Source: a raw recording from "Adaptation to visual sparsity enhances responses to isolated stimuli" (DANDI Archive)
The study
The authors image genetically targeted motion-vision neurons in the optic lobe of living, head-fixed female Drosophila (2-7 days old) by two-photon microscopy during light and dark patterns, and ask whether responses depend on stimulus sparsity (contrast changes rare and isolated, or dense).

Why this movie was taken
It is one of many recordings across cell types and sensors, not chosen for its content. Mi1 neurons (ON-pathway medulla cells) express GRAB-ACh3.0, brighter with more extracellular acetylcholine (w-/+; GACh3.0/+; R19F01/+; 930 nm). Top: fluorescence. Bottom: change from each pixel's clip median (grey none, white brighter, black dimmer). One plane, first minute (0-59.62 s) of 15 min; 156 frames, each averaging 5 raw frames at a stated 13 frames/s (the file also gives 3), so about 0.38 s apart. Background subtracted, smoothed (more strongly below), fixed contrast. Stimulus identity and times, and scale, are not recorded; orientation may be rotated or mirrored. Large alignment jumps were undone in 257 raw frames; remaining whole-image jumps are not neural. Paired black and white edges may be motion, faint stripes stray stimulus light, speckle photon noise. Bleaching is uncorrected.

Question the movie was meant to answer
Does the acetylcholine signal at Mi1 cells change during visual stimulation, and if so where and when?

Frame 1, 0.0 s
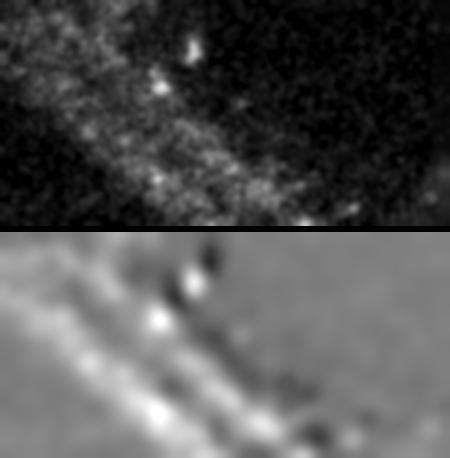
Mi1 neurons relay brightness increments through the fly's medulla, roughly one per retinotopic column, with arbors branching at set depths. From other work, the photoreceptor-driven lamina cell L1 inhibits Mi1, so Mi1 depolarises to light increments [PMC6079023]. Mi1 then releases acetylcholine, notably onto the motion-detecting T4 dendrites in the deepest medulla layer [PMC5435463]. Here Mi1 carries GRAB-ACh3.0 on its surface, so the sensor reports acetylcholine just outside these cells. That transmitter could come from Mi1 itself or from cholinergic neighbours such as L5 and Tm3, and it is not a readout of Mi1 voltage. The experiment asks whether light and dark patterns change this acetylcholine, and in which layers.

At the start, sensor-bearing Mi1 processes form an oblique band with two denser, roughly parallel strips, probably arbors at two medullary depths, though the layers cannot be named from this plane. A few compact bright spots at and beyond one edge may be thicker neurites or dense membrane. The dark flanks beside the spots and along one strip show that the tissue sits displaced from its usual position, which accounts for the striping. It does not account for the band's overall fluorescence, which is about 45% above its median once the tissue's position is followed. Acetylcholine may already be raised as the recording begins, or the sensor may not yet have bleached; one frame cannot decide.

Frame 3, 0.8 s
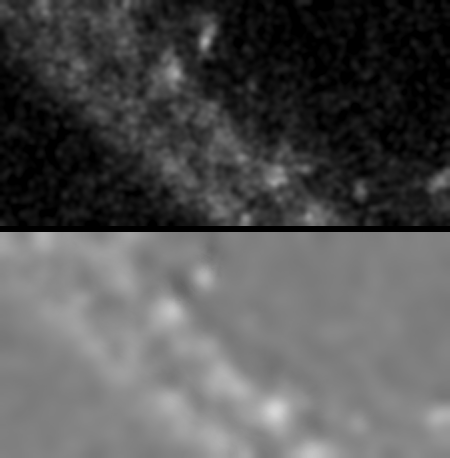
Acetylcholine around the Mi1 arbors is probably falling from a raised starting level, while the tissue slides back toward its usual position. The compact spots and both strips move together in one direction, slightly by 0.4 s and further by 0.8 s, onto the places where the dark flanks lay. Those flanks fade as the tissue fills them, which supports the earlier reading of displacement. A patch that brightens near the edge of the view beyond the band probably moved in with the rest.

With this movement followed, the band's fluorescence still drops by about 11% between 0.4 and 0.8 s. The two strips lose similar fractions, so the greater apparent fading of the strip farther from the spots is mostly displacement and not layer-specific transmitter loss. Four other flies with the same sensor in Mi1 start bright and dim by roughly 10 to 35% over the same 0.8 s, including one whose tissue hardly moves. Cholinesterase clearing acetylcholine released as the stimulus or laser came on would explain a shared decline, but fast bleaching of the sensor could too.

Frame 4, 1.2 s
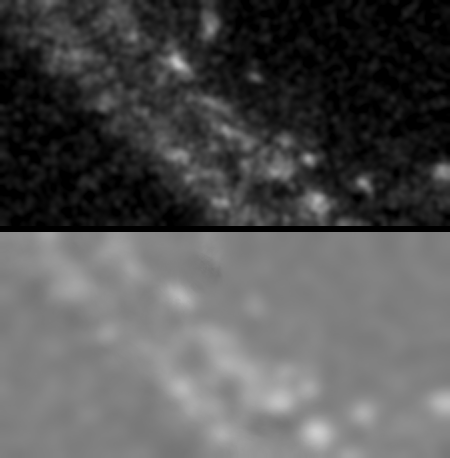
Mi1 processes come into sharper relief as the tissue moves a little farther the same way. Strands and puncta now stand out in the strip nearer the compact spots, and a thin process seems to cross the gap between the strips, perhaps a Mi1 neurite linking two arbor depths. This sharpening suggests that the tissue moved less during this frame's averaging, or that the focal depth changed. It leaves the band's mean fluorescence almost unchanged, so focus explains the new texture better than it explains the decline just before.

The changes are patchy: some outlying puncta brighten, while the large spot at the band's edge spreads and loses its bright centre. Acetylcholine released around Mi1 would probably alter the signal along neighbouring arbors, whereas refocusing readily gives such a mixture. Several spots still exceed their median with weaker dark flanks, so bleaching or a different depth may add to displacement. No new acetylcholine rise can be identified.

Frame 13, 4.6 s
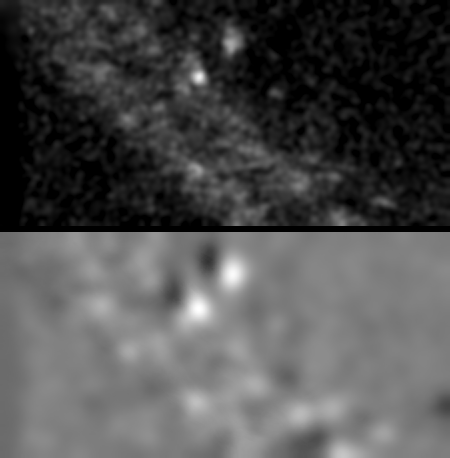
Acetylcholine around the Mi1 arbors probably rises in a brief pulse at 4.2 s, just before the tissue jumps. After sinking through 3.5 s, the band gains about a quarter in fluorescence by 4.2 s along nearly the whole of both strips, and has lost most of this by 4.6 s. At 4.2 s the tissue is close to its usual place, so displacement does not explain the gain, and bleaching would work against it. Four other flies carrying this sensor in Mi1 also brighten at 4.2 s, which points to a shared visual stimulus, perhaps a flash over the whole field, although its time is not recorded.

Movement disturbs both sides of this pulse. The tissue jumps for one frame at 2.7 s and again at 4.6 s, each time mainly along the band, and at 4.6 s a blank margin opens, so realignment contributes. The dark flanks at the spots' old places are therefore displacement.

The spots also blur, fade at 2.3 s and sharpen again, probably thick Mi1 neurites shifting in depth. The thin process seen crossing between the strips at 1.2 s does not stay distinct, so its identity as a linking neurite is now less certain.

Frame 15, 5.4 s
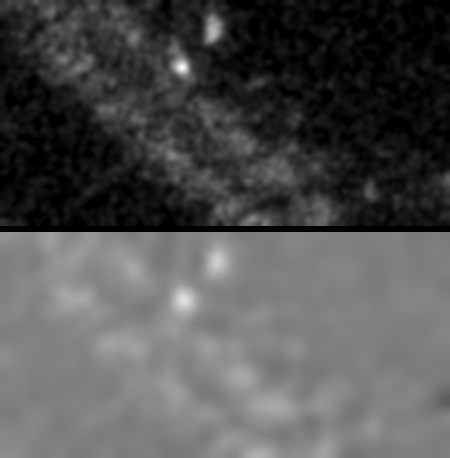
The Mi1 arbors have returned close to their usual position, and no acetylcholine response stands out from that recovery. Both strips and the compact spots shift back together by 5.0 s, the blank margin closes, and the strong dark flanks beside the spots vanish, supporting displacement as the main cause of the 4.6 s contrast.

By 5.4 s the two spots exceed their median again without clear dark partners. Acetylcholine could have risen locally, but the excess sits slightly to the side toward which they were displaced at 4.6 s, so residual offset or a small depth change of thick Mi1 neurites is a simpler explanation. The modest excess along the strips is patchy and shifts: stretches of the strip farther from the spots are brighter at 5.0 s, then parts of the nearer strip as the gap between them becomes clearer. That fits a changing optical section better than a sustained, layer-specific release, though small transmitter changes could be hidden. Remaining general excess may also reflect less bleaching this early.

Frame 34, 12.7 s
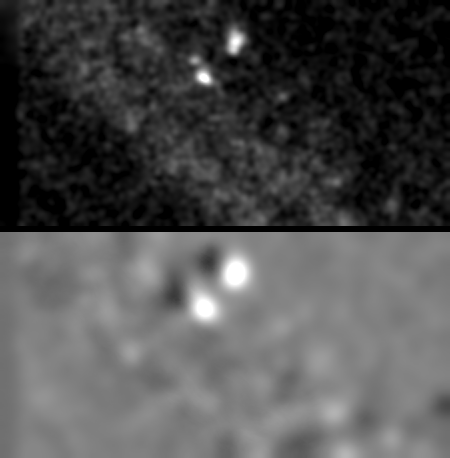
Acetylcholine around the Mi1 arbors rises in a regular rhythm, peaking at 6.2, 8.1, 10.0 and about 12 s, some 2 s apart like the step from 4.2 to 6.2 s. Each pulse lifts the band by roughly 20 to 50% above the preceding low, lasts under about a second and spans both strips almost at once. Four other flies pulse at nearly the same times, so a repeated full-field flash is the likely cause. Mi1 itself, or other cholinergic cells driven by the same light, could release the transmitter.

Movement overlays the rhythm without producing it: the tissue is almost still at 6.2 and 10.0 s, but jumps at 8.5 and again from 12.3 to 12.7 s, which deepens some of the dips after a peak. At 10.4 s each compact spot appears twice, as expected if one averaged frame catches two positions.

The spots follow focus more than the pulses. They nearly vanish at 6.5 s while puncta in the nearer strip stand out through 7.7 s, and are back by 8.5 s as those puncta fade, which suits thick neurites passing through the plane. By 12.7 s they are sharp and displaced, with dark flanks at their old places, while the strips dim after the latest pulse.

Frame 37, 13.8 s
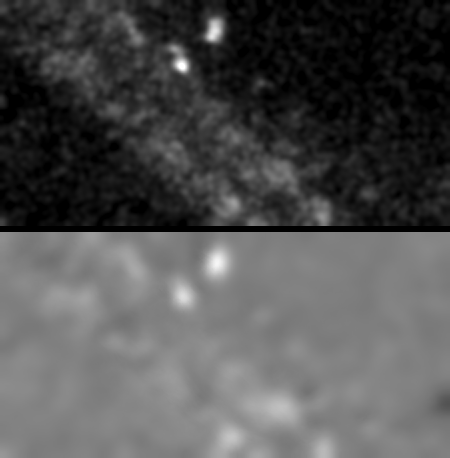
Acetylcholine around the Mi1 arbors is probably rising again as the tissue settles, about 2 s after the last pulse. The band gains roughly 30% from 13.1 to 13.8 s, although part of this may come from sharper tissue. The blank margin has closed by 13.1 s, but each compact spot appears twice. The displaced copy weakens at 13.5 s and is gone by 13.8 s, as expected if each averaged frame holds a shrinking share of time in the displaced position.

Both strips and the gap between them become distinct again by 13.8 s. Bleaching would not reverse within a second, so it was not the main cause of the 12.7 s dimming. Clumps along both strips, away from the compact spots, now exceed their median without clear dark partners. They could be column-sized Mi1 arbor clusters coming into focus, yet the gain in mean fluorescence and its timing in the 2 s rhythm favour released acetylcholine.

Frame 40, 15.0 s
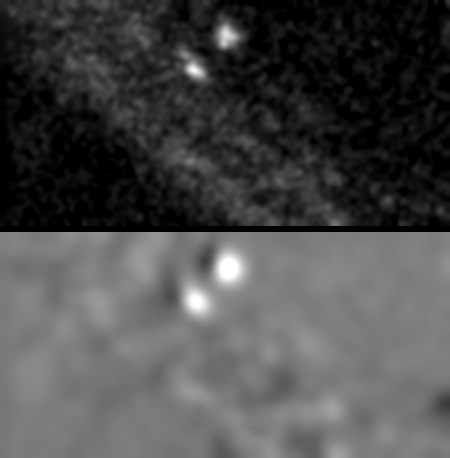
Acetylcholine around the Mi1 arbors peaks again at 14.2 s, on the 2 s schedule of the earlier pulses, and then falls. With the tissue nearly steady, the 13.8 s clumps join a near-continuous excess along both strips, about 40% above the 13.1 s low. The stimulus therefore probably reaches most of the columns in view. Four other flies also peak at 14.2 s. The darker gap and outer edge of the strip nearer the spots suggest that a sharper section or slight offset adds contrast, but does not set the timing.

By 14.6 s both strips dim and the spots blur and begin to shift; by 15.0 s they have moved farther and dark flanks mark their old places. The spots' larger excess now comes mainly from displacement, since they are not clearly brighter in raw fluorescence. The strips' fall after a pulse fits acetylcholine clearance, while blur and movement probably deepen it.

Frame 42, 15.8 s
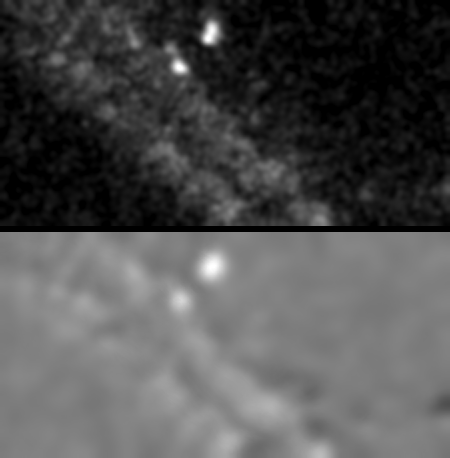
Acetylcholine around the Mi1 arbors is probably climbing toward another pulse as the tissue returns. The band gains about 30% from its 15.0 s low by 15.8 s, the same slow build-up seen before the earlier 2 s peaks, although recovering sharpness contributes. At 15.4 s each compact spot appears twice while the strips stay dim and smeared, as expected if that average mixes two tissue positions. By 15.8 s the spots are single and sharp without dark flanks, and both strips break into distinct clumps, probably column-sized arbor clusters, with a clear gap between them.

The strip nearer the spots now carries the more continuous excess, strongest toward its end away from them, with a darker outer edge, much as at 14.2 s. The two strips have gained together in every pulse so far, so this difference need not mean release at one depth. A similar optical section would emphasise the nearer strip too.

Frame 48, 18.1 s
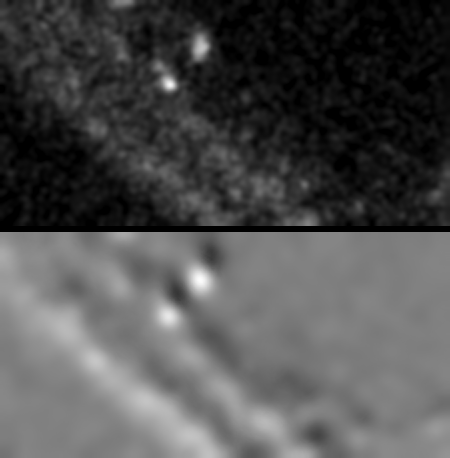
Acetylcholine around the Mi1 arbors reaches another peak at 16.2 s, again 2 s after the last. Both strips brighten together along their length, about 50% above the 15.0 s low, then drop by a quarter within one frame. The tissue hardly moves sideways from 15.8 to 16.2 s, and four other flies peak within a frame of this time, so a shared visual event is likelier than focus. The compact spots brighten and fade too, and dim further than the strips. A depth change therefore probably coincides with the fall and makes it look more abrupt than clearance alone.

The spots stay faint through 17.3 s, when a remote punctum, dark against its median at 16.2 s, becomes bright, as expected for a different optical section. No new rise builds along the strips over these two seconds.

At 17.7 s the spots smear, and by 18.1 s the tissue has shifted across the band, away from the spots' side. The strong striping is therefore mostly displacement, because the band's fluorescence is close to its level at 17.3 s.

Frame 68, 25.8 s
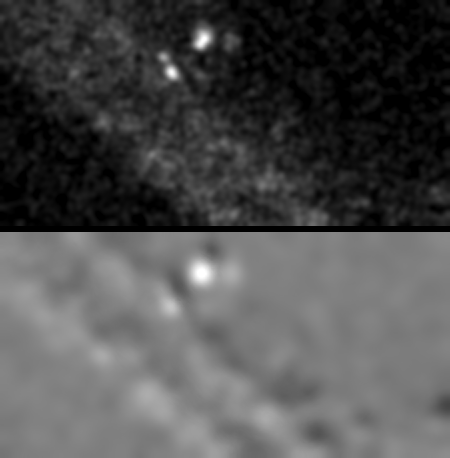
The rhythmic acetylcholine pulses around the Mi1 arbors stop: none follows the 16.2 s peak, and band fluorescence stays within a few per cent from 18.5 to 25.8 s. Four other flies also lose the 2 s rhythm after about 16.5 s, so the stimulus probably changed and the fly did not simply stop responding. This quiet stretch also shows what the band does under lasting displacement without a pulse.

The Mi1 tissue stays displaced for several seconds and then creeps back, unlike the earlier brief jumps. Both strips and the compact spots shift farther until about 19.6 s, with a blank margin opening, then drift back together. The paired bright and dark stripes weaken as they return. Their persistence reflects a lasting offset, perhaps slow brain movement plus realignment, rather than sustained release at two depths.

The larger spot brightens by 20.8 s and stays bright without a matching rise along the strips. A thick Mi1 neurite moving into focus is likelier than local transmitter release. By 25.8 s both spots have faint copies displaced by the same amount, so a brief jump within the averaged frame explains the apparent new spot. A small or local acetylcholine change could be hidden.

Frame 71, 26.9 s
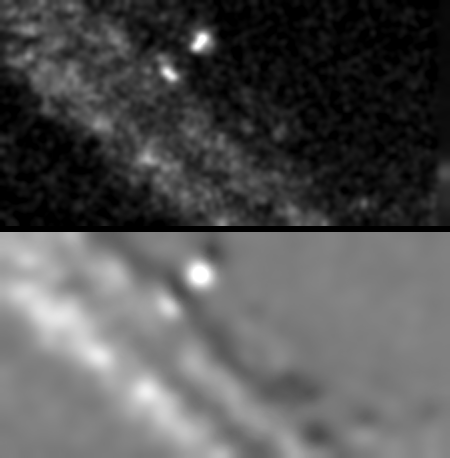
Acetylcholine rises strongly around the Mi1 arbors at 26.9 s, first at the end of the band beside the compact spots. The strip farther from the spots changes little at 26.2 s, gains a bright clump at 26.5 s, and by 26.9 s gains 50 to nearly 100% along its half toward that end. The nearer strip gains up to about 35% at the same end, while the far ends of both strips have hardly begun. Unlike the earlier pulses, this rise therefore starts in only some columns, as a bright edge or bar entering their part of the visual field could cause. Four other flies also brighten at about 27 s, so a visual stimulus is the likely cause, although its time is not recorded.

The compact spots stay sharp and unchanged, the tissue shifts by only a small amount, and bleaching would lower the signal. Dark flanks beside the spots and nearer strip show the lasting offset toward the farther strip, and a narrow margin opens at 26.9 s. A tilt sparing the spots could still alter the balance between the two strips, so the larger gain in one of them is not firm evidence of release at one depth.

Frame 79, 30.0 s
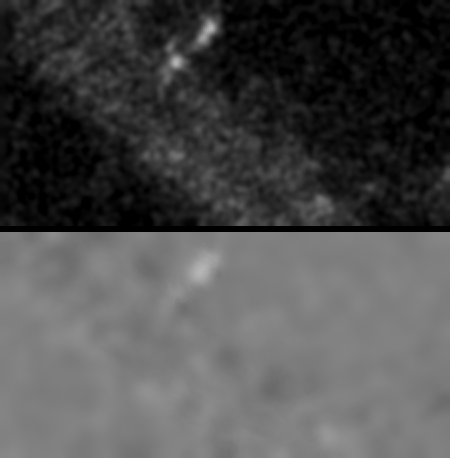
Acetylcholine release sweeps along the Mi1 columns: the rise that began at the end beside the compact spots at 26.9 s reaches the opposite end by 27.3 to 27.7 s and is largely gone by 28.1 s. Both strips take part and advance together within a frame, so two depths of the same columns are probably activated in turn. Neighbouring columns view neighbouring points, so an object or edge moving across the visual field would produce this. Two other flies show an advance in the same direction along the similarly oriented band at about 27 s. The compact spots stay sharp and almost still, which makes a travelling tilt a poor explanation, and sideways displacement and bleaching cannot produce it.

The stripes persisting at 29.6 s are largely offset: by 30.0 s the tissue snaps back, the margin closes and both strips sit near their median. The spots now look dimmer and drawn out, probably thick neurites caught in another plane or mid-movement.

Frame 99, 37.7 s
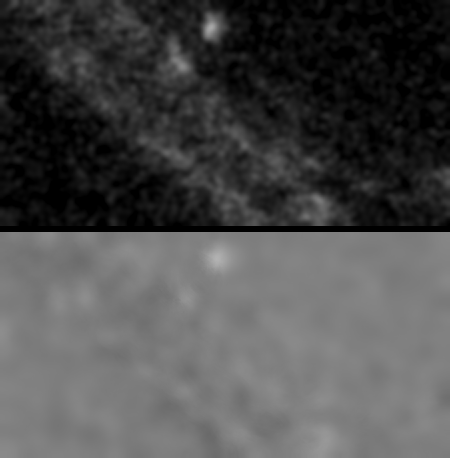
Acetylcholine around the Mi1 arbors shows no pulse or sweep here; the band's fluorescence stays within about 10% while sinking slowly, as bleaching would allow. This suggests that no strong stimulus crosses these columns from 30.4 to 37.7 s.

Different parts of the tissue instead trade brightness while moving little sideways. At 31.2 to 32.7 s the compact spots dim to about their median or below. Meanwhile, clumps in the nearer strip, toward its end away from the spots, brighten together with a remote punctum and the patch at the edge of the view. By 35.0 s this has reversed: the spots are sharp and bright, those clumps are near their median, and fine processes appear between the strips. The same exchange occurred between 6.5 and 8.5 s, so the focal plane probably tilts or shifts in depth repeatedly.

These shifts change small structures without moving along the band. They look unlike the 27 s sweep, which crossed both strips while the spots held steady. At 37.7 s both strips lie close to their median, with only the larger spot clearly in excess.

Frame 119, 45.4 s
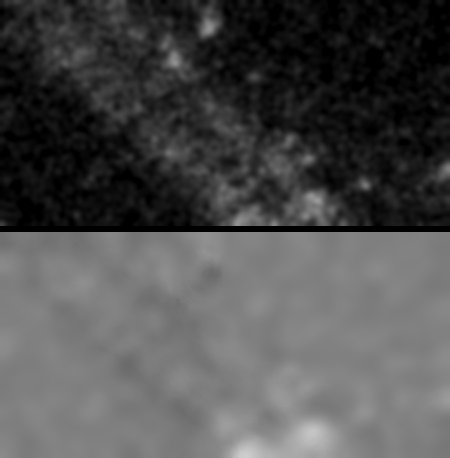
Acetylcholine release sweeps along the Mi1 columns again, now in the opposite direction to the 27 s event. At 38.5 s both strips brighten at the end away from the compact spots; the excess reaches the middle by 38.8 s and the end beside the spots at 39.2 s, then fades by 39.6 to 40.0 s. Local gains reach about 70% in the farther strip and 50% in the nearer. The tissue jumps only in the middle frame, 38.8 s. The first and last positions of the sweep are seen in tissue near its usual place, so displacement cannot account for it. Other flies also brighten at 38 to 39 s, and two show an advance in the same sense, so an object or edge moving back across the visual field is the likely cause.

Between sweeps the strips lie near or slightly below their median, and the exchange of brightness among the spots, nearer-strip puncta and edge patch at about 43.5 s looks like focus. At 45.4 s clumps at the end of both strips away from the spots brighten together, without dark partners. They lie where the 38.5 s sweep began, so acetylcholine is probably rising there again at two depths of the same or neighbouring columns.

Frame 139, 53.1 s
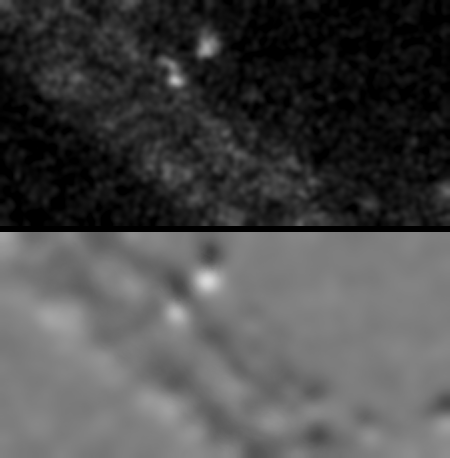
The acetylcholine rise that began at 45.4 s travels along the Mi1 columns toward the end beside the compact spots, repeating the 39 s sweep. The excess lies in the lower-middle stretch of both strips at 45.8 s, nearer the compact spots at 46.2 s and weakly at the end beside them at 46.5 s, while the clumps where it began have already dimmed. Local gains reach about 70% in the farther strip and 55% in the nearer. The tissue stays within a few pixels of its place, so neither displacement nor bleaching explains the movement. Other flies brighten between 45 and 47 s, as a shared stimulus would cause.

After 46.5 s puncta in the nearer strip and the patch at the edge of the view stay bright with dim compact spots, and again at about 51 to 52 s, the familiar exchange of focus. A small patch at the end of the farther strip beside the spots brightens from 48.5 to 49.6 s; local release or a change of section could produce it, and the faint strands at 49.2 s do not last.

By 53.1 s the whole tissue has jumped. Sharp, bright spots with dark partners, alongside dim strips, indicate displacement and probably a different plane, not layer-specific acetylcholine release.

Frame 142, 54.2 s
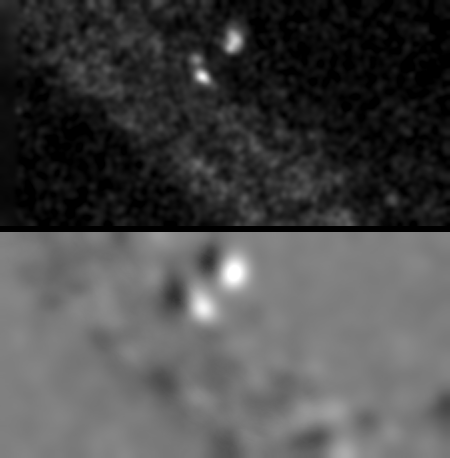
Acetylcholine around the Mi1 arbors shows no identifiable rise here; the tissue partly returns from one displacement and then jumps in another direction. From 53.1 to 53.9 s the compact spots sharpen and the larger one brightens in raw fluorescence, while its dark partner fades and both strips stay dim. Thick Mi1 neurites coming into better focus, with less blur, explain this more simply than transmitter release confined to them.

By 54.2 s a blank margin has opened and both spots have shifted mainly along the band, leaving strong dark partners at their old places. The striping along the arbors largely disappears at the same moment, probably because a strip sliding along its own length overlaps itself, whereas the 53.1 s shift across the band exposed its edges. This supports displacement, not layer-specific acetylcholine, as the source of those stripes. Patchy bright and dark clumps near the band's far end also fit misaligned arbor clusters, although a small local change could be hidden.

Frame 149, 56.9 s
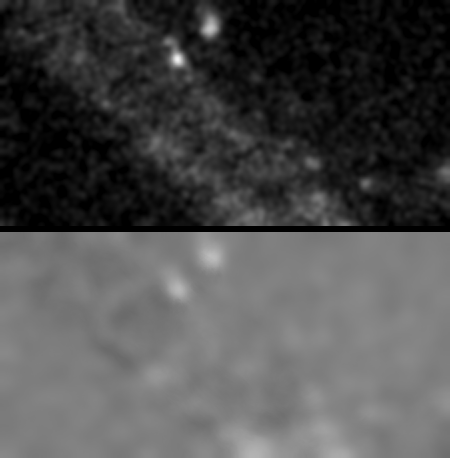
Acetylcholine release sweeps along the Mi1 columns once more, from the end beside the compact spots to the end away from them, the direction of the 27 s event. The tissue returns by 54.6 s with dim strips and stays near its usual place through 55.4 s. The excess then appears at the end beside the spots at 55.8 s, partway along both strips at 56.2 s and at the opposite end at 56.5 s; a weaker excess remains there at 56.9 s. Local gains reach about 50 to 90% in the farther strip and 30 to 60% in the nearer.

The tissue is displaced from 55.8 to 56.5 s, but by an almost constant amount and to nearly the same place as at 54.2 s, when both strips were dim. Displacement therefore cannot produce an excess that moves between frames. The compact spots hold their brightness meanwhile, which makes a sweeping tilt unlikely. The remote punctum and edge patch also exceed their median, so a small focus change may coincide. Several other flies brighten between 56 and 57 s, so a moving visual stimulus is the likely cause, with neighbouring columns releasing or receiving acetylcholine in turn.

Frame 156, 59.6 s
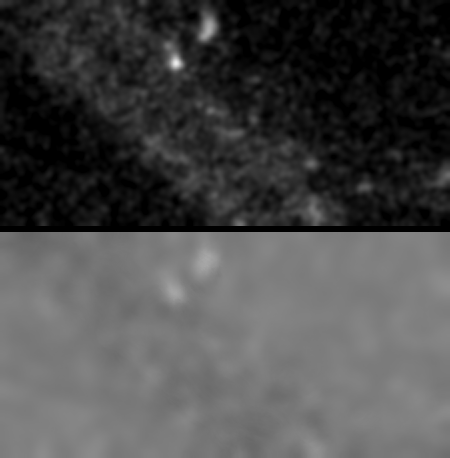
Acetylcholine around the Mi1 arbors returns to a low level once the 56 s sweep has left the band. The excess at the last end it reached is largely gone by 57.3 s, within about 0.8 s of its peak there, a rate that clearance plus sensor recovery could give. The remote punctum and the patch at the edge of the view dim too, so a small focus change may add to the loss, although the compact spots stay bright.

No new rise follows. Through 59.6 s both strips sit near or slightly below their median, about a quarter lower than at 18 to 26 s, as slow bleaching would allow. The spots draw out at 59.2 s and are sharper again at 59.6 s, so brief movement continues.

Across this minute, Mi1's surroundings gained acetylcholine in two patterns: seven pulses about 2 s apart from 4.2 to 16.2 s, across most of both strips at once, and four sweeps along the columns at about 27, 39, 46 and 56 s. Their timing is shared with other flies, so they are very probably visual, although which stimulus caused each is not recorded.

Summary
Mi1 neurons relay brightness increments through the medulla, roughly one per column. The GRAB-ACh3.0 on their membranes reports acetylcholine outside them, from Mi1 itself or cholinergic neighbours, rather than their voltage. Here Mi1 arbors form two parallel strips, probably at two medullary depths, beside compact spots that are probably thick neurites.

Acetylcholine changed in three phases. The signal began high and fell over the first 3 s. It then pulsed along most of both strips at once, seven times about 2 s apart (4.2, 6.2, 8.1, 10.0, about 12, 14.2 and 16.2 s), each time by roughly 20–50%. After about 10 s without pulses, it rose in four sweeps along the band: at 27 s away from the end beside the spots, at 39 and 46 s back toward it, and at 56 s away again. Each crossed the visible columns in roughly 0.5–1.2 s, with the two strips in step.

Movement overlaid this. The tissue jumped repeatedly (2.7, 4.6, 8.5, 12.3–12.7, 38.8, 53.1, 54.2 s) and sat offset from about 18 to 30 s. Spots and puncta exchanged brightness as the focal plane shifted (6.5–8.5, 31.2–35.0 s). Band fluorescence also sank by about a quarter between 18–26 s and the end, probably mostly through bleaching.

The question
Yes: the acetylcholine signal at Mi1 changes, and very probably in response to visual stimulation. Four other flies carrying the same sensor in Mi1 pulse within a frame or so of the same seven times, stop when this fly does, and brighten again near 27, 38–39, 45–47 and 54–57 s. Animals that move independently would not share such timing by chance, and the steadiest of them hardly moves at all. The dark tissue beside the band does not pulse, so stray light is a poor explanation. Pulses across most of both strips suggest full-field flashes; sweeps in both directions suggest edges or objects moving across the field. Both strips respond. The stimulus itself is not recorded, so its identity, polarity and sparsity cannot be read here. Movement distorts the size and shape of single responses, and the strong striping at 0.0 and 18.1 s is mostly displacement.

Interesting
1. The sweeps follow the order of columns, so acetylcholine seems to stay local enough to map the position of a moving stimulus (moderate to high confidence). Aligning the stimulus record and mapping each column's receptive field would test it; an acetylcholine-insensitive sensor should abolish it.

2. The strip nearer the spots gained as much as or more than the farther one during most pulses, but less during all four sweeps. Flashes and moving stimuli might recruit the two depths differently. Confidence is low, because the focal plane also changed; volumetric imaging with a red membrane marker and interleaved stimuli would separate these.

3. The high start fell within about 3 s in all five flies. It may be a response to the stimulus or laser coming on, or fast bleaching. Starting the laser well before the screen would distinguish them.

